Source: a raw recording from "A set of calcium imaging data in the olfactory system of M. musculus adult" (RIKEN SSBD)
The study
Two-photon GCaMP imaging in living adult mice of olfactory sensory neurons and of mitral/tufted cell dendrites in olfactory bulb glomeruli, under controlled nasal airflow. Trials vary airflow rate, odor, dilution, and periodic versus continuous airflow.

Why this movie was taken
It is one trial of a concentration series, in a tracheotomized mouse with artificial sniffing (one cycle per 0.6 s, inferred). The indicator is GCaMP3; the signal is taken to come from mitral/tufted dendrites in glomeruli (inferred). Odor: benzaldehyde 1:300, read from the file label. Stimulus times were not recorded; onset at about 55 s is inferred from sampled trials of the series, and the offset is not given. Both panels show the same 501 x 24 µm strip (0.66 µm per pixel). Top: gray fluorescence. Bottom: dF/F against the mean of 48-53 s, blurred by 4 µm: black no change, red +30%, yellow +80%, white +150% or more, blue -25%, cyan -50%. There are 198 frames, 0.111 s apart, each the mean of 3 scans, covering 48.0-69.8 s of a 73 s recording. Motion and bleaching are not corrected, and the fixed scale can clip strong signals. No glomerulus is labelled.

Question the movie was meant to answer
Does fluorescence along the strip change around odor presentation, and if so where, when, in which direction, and with any relation to the sniff cycle?

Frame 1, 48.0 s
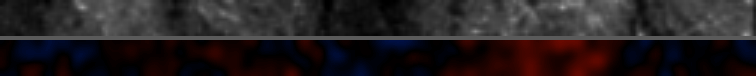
Mitral and tufted cells are the output neurons of the olfactory bulb, and this strip probably crosses several glomeruli where their apical dendritic tufts receive olfactory sensory axons. Each glomerulus collects axons from neurons expressing one odorant receptor type, so an odor is encoded by which glomeruli respond, how strongly and when. Sensory glutamate release depolarizes the tufts and calcium enters; GCaMP3 reports that calcium with a slow decay that smooths fast events. Periglomerular and short-axon cells can also suppress the tufts. Because the tracheotomy separates breathing from nasal airflow, the artificial sniff sets when air, and later benzaldehyde, reaches the epithelium. Airflow alone can drive some glomeruli, since many sensory neurons are also mechanosensitive; in other rodent recordings it drives sensory axons in about half of them [PMC13116878].

At 48 s, before the inferred odor onset, the tissue shows textured neuropil patches separated by darker gaps, perhaps glomeruli and the cells or vessels between them. Within the widest textured patch, tufts across about 65-80 µm sit slightly above their own 48-53 s mean, by about 5-10%, while their neighbours scatter around zero. These tufts may be in the active phase of an airflow-driven or spontaneous calcium fluctuation; a single frame cannot separate these from slight tissue movement or show sniff locking.

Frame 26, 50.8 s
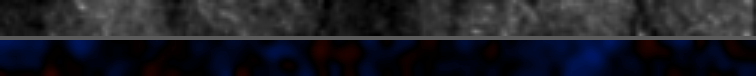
The mitral and tufted tufts are still in their pre-odor state, with small calcium fluctuations and no sustained response, but some of them already pulse with the artificial sniff. In the half of the textured patch nearer the dim region, calcium rises and falls about every 0.6 s by roughly 5-10%, peaking near 49.3, 49.9 and 50.5 s. That spacing matches the inferred sniff cycle, so rhythmic airflow probably drives this glomerulus before any odor arrives. The dim region pulses more weakly, near 49.4 and 49.9 s, and is back at or below baseline by 50.3 s.

The farther half of the patch behaves differently. Its early excess returns briefly at 48.6 s, is gone by 49.0 s and gives way to a small dip, with no 0.6 s rhythm. What I called one patch is therefore more likely two glomeruli with different receptor input. The difference between adjoining tissues also argues against movement or focus as the source of the rhythm, since either should affect both. Without an airflow trace, sniff locking is inferred from the period alone. An odor response would have to exceed this background.

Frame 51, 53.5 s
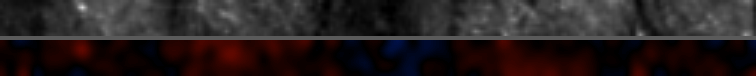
The mitral and tufted tufts are still fluctuating in separate, glomerulus-sized domains before the inferred odor onset, with no lasting response. The nearer half of the textured patch keeps pulsing once per inferred sniff, with peaks at about 51.1, 51.7, 52.3, 52.9 and 53.4 s, so its airflow-locked drive is steady. The farther half, low through 51.7 s, makes one isolated rise at 53.0 s, to about +15% across about 60 µm, and this excess has mostly gone by 53.3 s. The two halves thus differ in rhythm as well as in level, and the divide stays at the same place, which strengthens the case for two glomeruli over one with uneven activity.

On the other side of the dim region, tufts in a domain about 80 µm wide rise from 52.1 s to about +15% at 52.4 s, then decay with a smaller second peak at 53.0 s. This outlasts a single 0.6 s sniff but is nearly over by 53.3 s. Different airflow sensitivity of the receptor neurons, or shared activity among tufts within each glomerulus, could explain this independence; opposing signs alone do not demonstrate lateral inhibition.

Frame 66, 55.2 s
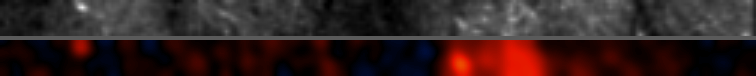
The mitral and tufted tufts of one glomerulus-sized domain, the half of the textured patch nearer the dim region, probably begin their odor response at 55.2 s. Within about 0.1 s they jump from just below baseline to roughly +25%, locally above +30%, across about 65 µm, well beyond the earlier fluctuations. The rise stops sharply at the recurring divide, while the farther half barely changes, strengthening the case for two glomeruli. The timing matches the inferred benzaldehyde onset, so strong receptor-driven glutamate input is likely, though one frame cannot show that it lasts. A small spot at the dim-region edge rises most, to about +40%, perhaps a strongly driven dendritic branch.

Before this, the same tufts dip near 53.8, 54.4 and 55.0 s and recover between, continuing their 0.6 s airflow rhythm. Their odor response starts when the next pulse in that series is due, as expected if odor enters with a sniff. The farther half is slightly up at 53.8 and 54.9 s, but these small rises are 1.1 s apart and do not follow the sniff.

A cell-sized spot far across the strip is already raised by about 10% before odor, so it is probably spontaneous activity or a focus shift.

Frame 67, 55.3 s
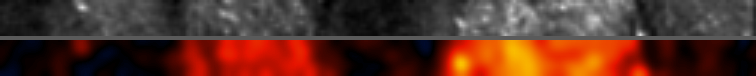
Benzaldehyde input has probably now recruited tufts in three glomerulus-sized domains. Within about 0.1 s, the nearer half of the textured patch climbs from roughly +25% to +45-60%. The farther half, almost unchanged at 55.2 s, jumps to about +35-55%, and the roughly 85 µm domain across the dim region reaches about +25-30%. The tufts brighten without shifting in the raw fluorescence, and the dim region and both ends of the strip stay near baseline, so this is local calcium entry rather than tissue movement.

The halves now look almost continuous, but their staggered start still favours two glomeruli; together they span about 135 µm, large beside the 78 µm median effective diameter of adult mouse glomeruli [PMC12686850]. The nearer half leads by about one frame, perhaps because its receptor neurons are more sensitive or reach threshold sooner. In other olfactory studies, such latency differences can carry odor identity and concentration. The silent ends may receive axons whose receptors respond weakly to benzaldehyde, or may simply respond later.

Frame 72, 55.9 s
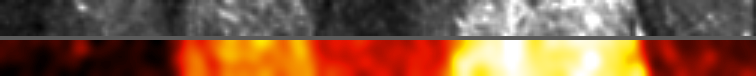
The tufts are now responding in pulses, probably one per sniff, with a different phase in each glomerulus. In the textured patch, the farther half climbs to about +80-110% by 55.4 s while the nearer half pauses. The nearer half then makes its own second step at 55.6-55.7 s, and the farther half steps again at 55.9 s, with both reaching or nearing the +150% ceiling. This alternation, at intervals of roughly 0.5 s, makes two separately driven glomeruli much more likely. The domain across the dim region peaks near 55.4 s, sags by 55.7 s and recovers at 55.9 s, in step with the farther half. GCaMP3 decays slowly, so a second pulse adds to the first.

The dim region, still near baseline at 55.6 s, rises late to about +25-30%. Scattered light alone is a poor explanation, because it stayed flat beside already bright neighbours; its tufts probably receive slower or weaker benzaldehyde input. The tissue beyond the patch also rises weakly.

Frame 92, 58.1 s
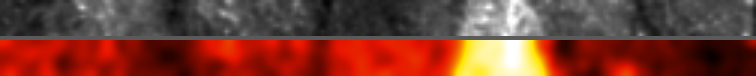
The benzaldehyde response has split into sustained, transient and late glomeruli, and in most of them each sniff adds its own pulse. Tufts in the farther half of the textured patch peak at 56.1-56.2 s, mostly at the ceiling, then fall to about +45% by 57.1 s and near +15% by 58.1 s. Meanwhile the adjoining nearer half stays around +100-135%, practically confirming two glomeruli. The fall, with a time constant of about 0.5 s, is near what GCaMP3 allows, so extra calcium entry there probably almost stopped. Receptor adaptation, or inhibition of the axon terminals or tufts, could do this; odor removal alone fits poorly while other tufts are still gaining.

The domain across the dim region peaks near +90% at 56.1 s, and its pulses then shrink, to about +55% at 57.2 s and +43% at 57.7 s. The dim region grows to about +60% at 57.1 s, then holds similar pulses, consistent with slower recruitment.

Tufts at the strip end beyond that domain now join late, with growing pulses of about +20, +25 and +30% at 56.4, 57.1 and 57.6 s. They were slow rather than silent. All these pulses recur about every 0.6 s, so sniff pacing is likely, whereas the farther half shows little of it once its fall is under way.

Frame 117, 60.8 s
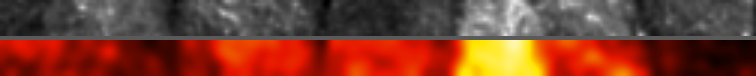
The tufts now follow the artificial sniff closely, each glomerulus with its own delay within the cycle. The strip end swings between about +15 and +33%, the dim region between +30 and +50%, the domain beside it between +15 and +40%, and the nearer half around +85-125%, all repeating about every 0.6 s. The strip end and the nearer half peak together, the dim region about 0.1 s later and the neighbouring domain about 0.2 s later. The last lag is a third of a cycle, which is why that domain can be high when the strip end is low. The timing changes abruptly at domain borders, as expected for separate glomeruli and not for tissue movement. Airflow-borne odor therefore reaches these receptors in pulses, and differences in receptor sensitivity or local circuitry probably set each delay.

The pulses shrink slowly in the nearer half, the dim region and the domain, suggesting mild adaptation, while the strip end holds steady.

Tufts in the farther half show no clear pulses but recover gradually from about +14% at 58.6 s to +33% at 60.8 s, with bright branches reappearing, so their earlier collapse was reversible. Waning inhibition, changing receptor input or altered odor delivery could each do this.

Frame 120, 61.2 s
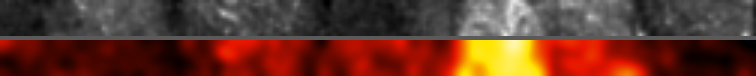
Tufts across the strip end, the neighbouring domain and the dim region lose calcium together, while the nearer half of the textured patch stays strongly active. The three weaker areas fall from roughly +20-30% to about +10-20%. What fails is the sniff rhythm: the strip end should rise again at about 61.2 s but keeps falling, and the nearer half makes only a small pulse near 61.1 s. The last full pulse came at about 60.6-60.7 s, so benzaldehyde delivery has probably ended or weakened, and what remains is largely GCaMP3 decay. Inhibition could add to the fall. The far end of the strip changes little, which argues against a large uniform artefact.

The nearer half eases to about +70-90%. Its signal was the largest, so its persistence need not mean continued receptor drive. The farther half, which does not follow the sniff, eases only slightly, to about +28%, and keeps a hotspot near its outer edge.

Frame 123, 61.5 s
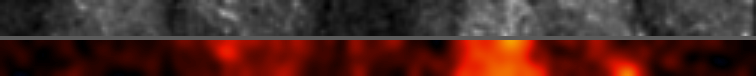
Tufts in the nearer half of the textured patch now lose their sustained calcium signal for the first time, falling from roughly +70-90% to about +35-40% in 0.3 s. The farther half drops alongside it, from about +28% to +12%, and the dim region and strip end also sink toward baseline. The domain across the dim region makes a small late rise to about +23% at 61.3 s, then falls to about +16%. The branches dim in place, so a shift in tissue is unlikely to explain the drop.

The dominant glomerulus loses more than half its signal with a time constant of about 0.5 s if it is heading for a lower floor, close to the indicator's own decay, so calcium entry has probably almost stopped. Odor offset is the leading explanation because glomeruli with very different response histories decline together and the sniff pulses of the response have ceased; broad inhibition remains possible.

The hotspot at the farther half's outer edge holds near +40%, peaking around +55%, perhaps a cell or branch that clears calcium slowly or has its own drive.

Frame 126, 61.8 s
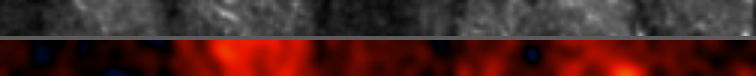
The dominant glomerulus, the nearer half of the textured patch, has now almost shut off. Its tufts fall smoothly from about +35-40% to +25%, then +17%, and finally about +10% or less at 61.8 s, with patches at baseline. This fall is fast for GCaMP3 returning to baseline, so calcium entry has probably stopped, possibly with added inhibition or the loss of drive that was present before odor. Fading benzaldehyde drive remains the leading explanation.

The other tufts do not follow. The domain across the dim region sinks to about +13%, then rises abruptly across its whole width to about +25% at 61.8 s, about one sniff after its small rise at 61.3 s. The farther half also gains slightly, while the strip end reaches baseline. At least one glomerulus is therefore still being excited. A new sniff carrying residual odor or airflow alone could drive it, as could release from inhibition. These opposite changes argue against a focus shift.

The hotspot begins to dim, slowly.

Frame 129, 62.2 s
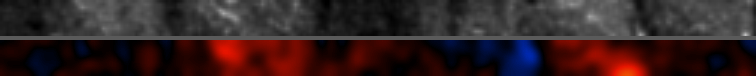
Tufts in the nearer half of the textured patch, which gave the strongest odor response, now begin to fall below their pre-odor calcium level. The dip starts beside the farther half at about 61.9 s and reaches roughly -5 to -15% there by 62.2 s, while the part toward the dim region has only just reached baseline. GCaMP3 decay alone would stop at baseline, so ongoing calcium entry has probably been reduced, perhaps by periglomerular inhibition, an afterhyperpolarization, or post-odor depression of receptor input. Bleaching or a focus shift is less likely because the adjoining farther half stays near +10-20%. The airflow-driven troughs before odor were about as deep, so only persistence would establish a lasting after-suppression.

The domain across the dim region stays near +24% at 61.9 s, then eases to about +15%, so its rise resembles one brief, possibly sniff-driven pulse rather than renewed sustained drive. The farther half's hotspot keeps dimming slowly, to about +33%.

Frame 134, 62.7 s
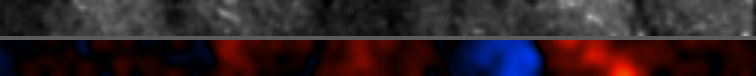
Tufts in the nearer half of the textured patch sink further below their pre-odor calcium level, and the suppression now fills almost the whole glomerulus, about 60 µm across. It is deepest beside the farther half, near -16%, locally -20%, and about -7% toward the dim region. The fall is smooth: the 0.6 s pulses that these tufts showed before odor are missing, and calcium has now been low for longer than one sniff, so a true after-suppression looks more likely. The pre-odor pulses imply airflow-driven calcium entry, and its loss would lower the mean in just this way. Adapted receptor neurons, inhibition of their terminals, or afterhyperpolarization of the tufts could each do this.

The farther half stays near +15%, with its hotspot around +30%, and the sharp border argues against general bleaching or defocus. The domain across the dim region decays to about +5%, while the dim region's tufts rise weakly to about +8%, perhaps another small sniff-paced input.

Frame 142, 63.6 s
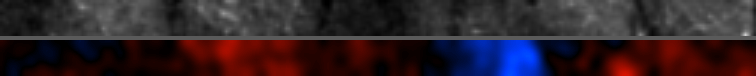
Tufts in the nearer half of the textured patch stay suppressed, so this is now a lasting after-response rather than a pause between sniffs. Their calcium has been below the pre-odor level for more than two 0.6 s cycles, at about -20 to -25% beside the farther half and -10% toward the dim region, with no sniff-paced recovery. The domain, the dim region and the tissue beyond the patch still make small pulses, so airflow itself has probably not stopped; the loss is specific to the glomerulus that was driven hardest. Adapted receptor input or prolonged inhibition would fit this better than a single brief afterhyperpolarization.

The farther half's tufts lose most of their remaining excess between 62.8 and 63.0 s, falling from about +15% to +7%, and are near baseline by 63.6 s. Its bright branch fades in the raw fluorescence too, so extra calcium entry has probably stopped. The hotspot dims with it, from about +30 to +20%, but remains above its surroundings, which suggests slow calcium clearance or some drive of its own.

The domain across the dim region pulses to about +10% at 63.2 s and rises again across its width at 63.6 s, while the dim region's weak rise fades after 63.2 s. Residual or airflow-driven input probably still reaches that domain.

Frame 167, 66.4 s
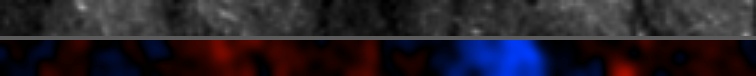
The mitral and tufted tufts of the nearer half of the textured patch remain suppressed, while the other glomeruli drift back toward their pre-odor calcium level. The suppression has now lasted about 4 s, some seven sniff cycles, and holds at roughly -20 to -25% beside the farther half and -10 to -13% toward the dim region, with no recovery. Its trace is almost flat, with less than a tenth of the sniff-paced swing it showed before odor. That is long for an afterhyperpolarization alone, so reduced receptor input or lasting inhibition of the airflow drive fits better. The neighbouring farther half and the strip end are at baseline and the tissue stays in place, which argues against uniform bleaching or a broad focus shift, but a stronger local loss of indicator signal is not excluded.

Across the dim region, the domain's tufts pulse to about +18-20% at 63.8 and 64.4 s, then fall to baseline by 65.3 s and recover only to about +5-9%. The dim region and the tissue beyond the patch keep small 0.6 s pulses, so airflow still drives some glomeruli. The farther half rises weakly, to about +9% near 64.4 s, then returns to baseline. The hotspot keeps fading, from about +20 to +13%, lagging its glomerulus.

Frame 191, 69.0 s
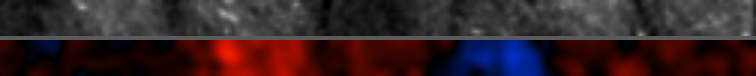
Tufts in the nearer half of the textured patch remain suppressed about 7 s after they first dipped, but the suppression is starting to wane. Beside the farther half, their calcium deficit eases from about -20% to -17% by 68 s and -13% by 69.0 s, and it is shallower toward the dim region. The strip end and the farther half sit at their pre-odor levels, which argues against uniform bleaching. A bright spot within this glomerulus flickers, briefly above baseline near 67.6-67.9 s, perhaps an active cell or branch. Slow recovery of adapted receptor input or fading inhibition would fit.

The neighbouring glomeruli have returned to small, independent swings. The farther half's tufts rise to about +14% at 67.3 s and are back near baseline by 67.7 s, while the suppressed tufts beside them hardly follow. The dim region and the tissue beyond the patch keep weak 0.6 s pulses, so airflow-driven input continues. The domain across the dim region climbs to about +18% at 69.0 s, similar in size to its pre-odor fluctuation, so airflow or spontaneous input probably causes it.

The hotspot has faded to about +10-15%.

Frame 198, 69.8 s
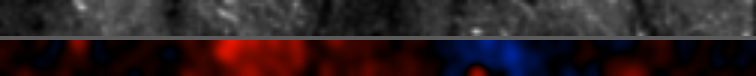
Tufts in the domain across the dim region are receiving pulsed input again, long after the main odor response. They reach about +22% across their width at 69.1 s, sink to roughly +9% by 69.5 s, then climb to about +14% by 69.8 s. That spacing suits the 0.6 s sniff, and the size resembles the pre-odor fluctuations, so airflow probably drives them, though residual odor is possible and little more than one cycle is visible here. The dim region and the farther half are also weakly raised at first and fall by 69.5 s, but the farther half does not follow the second rise.

The nearer half's tufts are now recovering. Their deficit halves in less than a second, from about -13% to -7% beside the farther half and from -8% to about -3% toward the dim region, and it is shrinking at the end of the movie. This return toward the pre-odor level is hard to explain by bleaching and suggests that adapted input or inhibition is being relieved, although a clear sniff pulse has not reappeared. The bright spot within this glomerulus rises to about +25% in the raw fluorescence from 69.7 s, perhaps an active cell or branch, or slight movement at the strip's edge.

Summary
Mitral and tufted cell dendrites gather receptor-specific sensory input in glomeruli, while local interneurons can restrain them; GCaMP3 reports the resulting calcium with slow decay. Before odor (48-55 s), tuft domains fluctuated by about 5-15%, and the nearer half of the textured patch pulsed every 0.6 s, probably driven by airflow. From 55.2 s this half rose, followed within about 0.1 s by the farther half and the domain across the dim region. Their different time courses and rhythms indicate two glomeruli in the patch. The farther half peaked near +150% at 56.1 s, collapsed to about +15% by 58.1 s, then recovered to about +33% at 60.8 s. The nearer half stayed around +85-135% with sniff-paced pulses. The dim region (about +60% at 57 s) and strip end (about +30%) joined late and pulsed too. Regular response pulses stopped after about 60.7 s, and from 61.2 to 61.8 s the nearer half shut off, probably because benzaldehyde was withdrawn. It then fell to about -10 to -25%, lost its airflow rhythm, and was partly recovered, near -3 to -7%, at 69.8 s. The domain across the dim region kept pulsing modestly.

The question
Largely answered. Fluorescence clearly changes near the inferred odor onset, and the change is local. Increases begin at 55.2 s and cover three domains at 55.3 s; the dim region, strip end and tissue beyond the patch follow between 55.6 and 56.4 s. By 61.2 s only the nearer half remains strongly raised; from 61.9 s it falls below baseline beside a still-raised farther half. A sniff-like rhythm is clear: during the response, a 0.6 s cycle carries about 85-95% of the short-term variation in the strip end, domain, dim region and nearer half. The strip end and nearer half peak together, the dim region about 0.1 s later and the domain about 0.2 s later. The farther half shows no clear rhythm before odor or during its partial recovery. These local phases argue against movement. A 1:2700 trial of the same strip starts and ends at about the same times, with smaller responses. The 0.6 s sniff period is itself inferred and there is no airflow trace, stimulus record or clean-air trial, so odor causation, offset and absolute sniff phase remain inferred.

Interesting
1. The strongest responder shows a suppression of almost 8 s, and its airflow rhythm almost vanishes while other glomeruli still pulse. This could mean adapted receptor axons or prolonged inhibition removing airflow drive. In the 1:2700 trial the dip lasts under 1 s and the rhythm then returns, which fits a dose-dependent effect. I am confident of the local drop, since neighbours stay at baseline and it starts to reverse; the mechanism is open. Clean-air trials, repeats and axon-terminal imaging would test it.

2. The farther half collapses and partly recovers while its neighbour stays active, and a similar early collapse occurs at 1:2700. Interneuron inhibition could explain this, but so could changing receptor input: elsewhere, suppressed mitral/tufted calcium nearly always came with reduced glutamate input [PMC8059884]. I am confident of the divergence, but the mechanism is a guess. Imaging receptor axons and tufts together, and local GABA receptor block, would help.

3. A hotspot at the farther half's outer edge fades more slowly than its glomerulus, from about +40% at 61 s to +10-15% after 66 s. It may be a periglomerular or tufted cell, or a branch with slow calcium clearance. My confidence is low to moderate, as movement at the edge is possible. High-resolution volume imaging with cell-type labels would identify it.

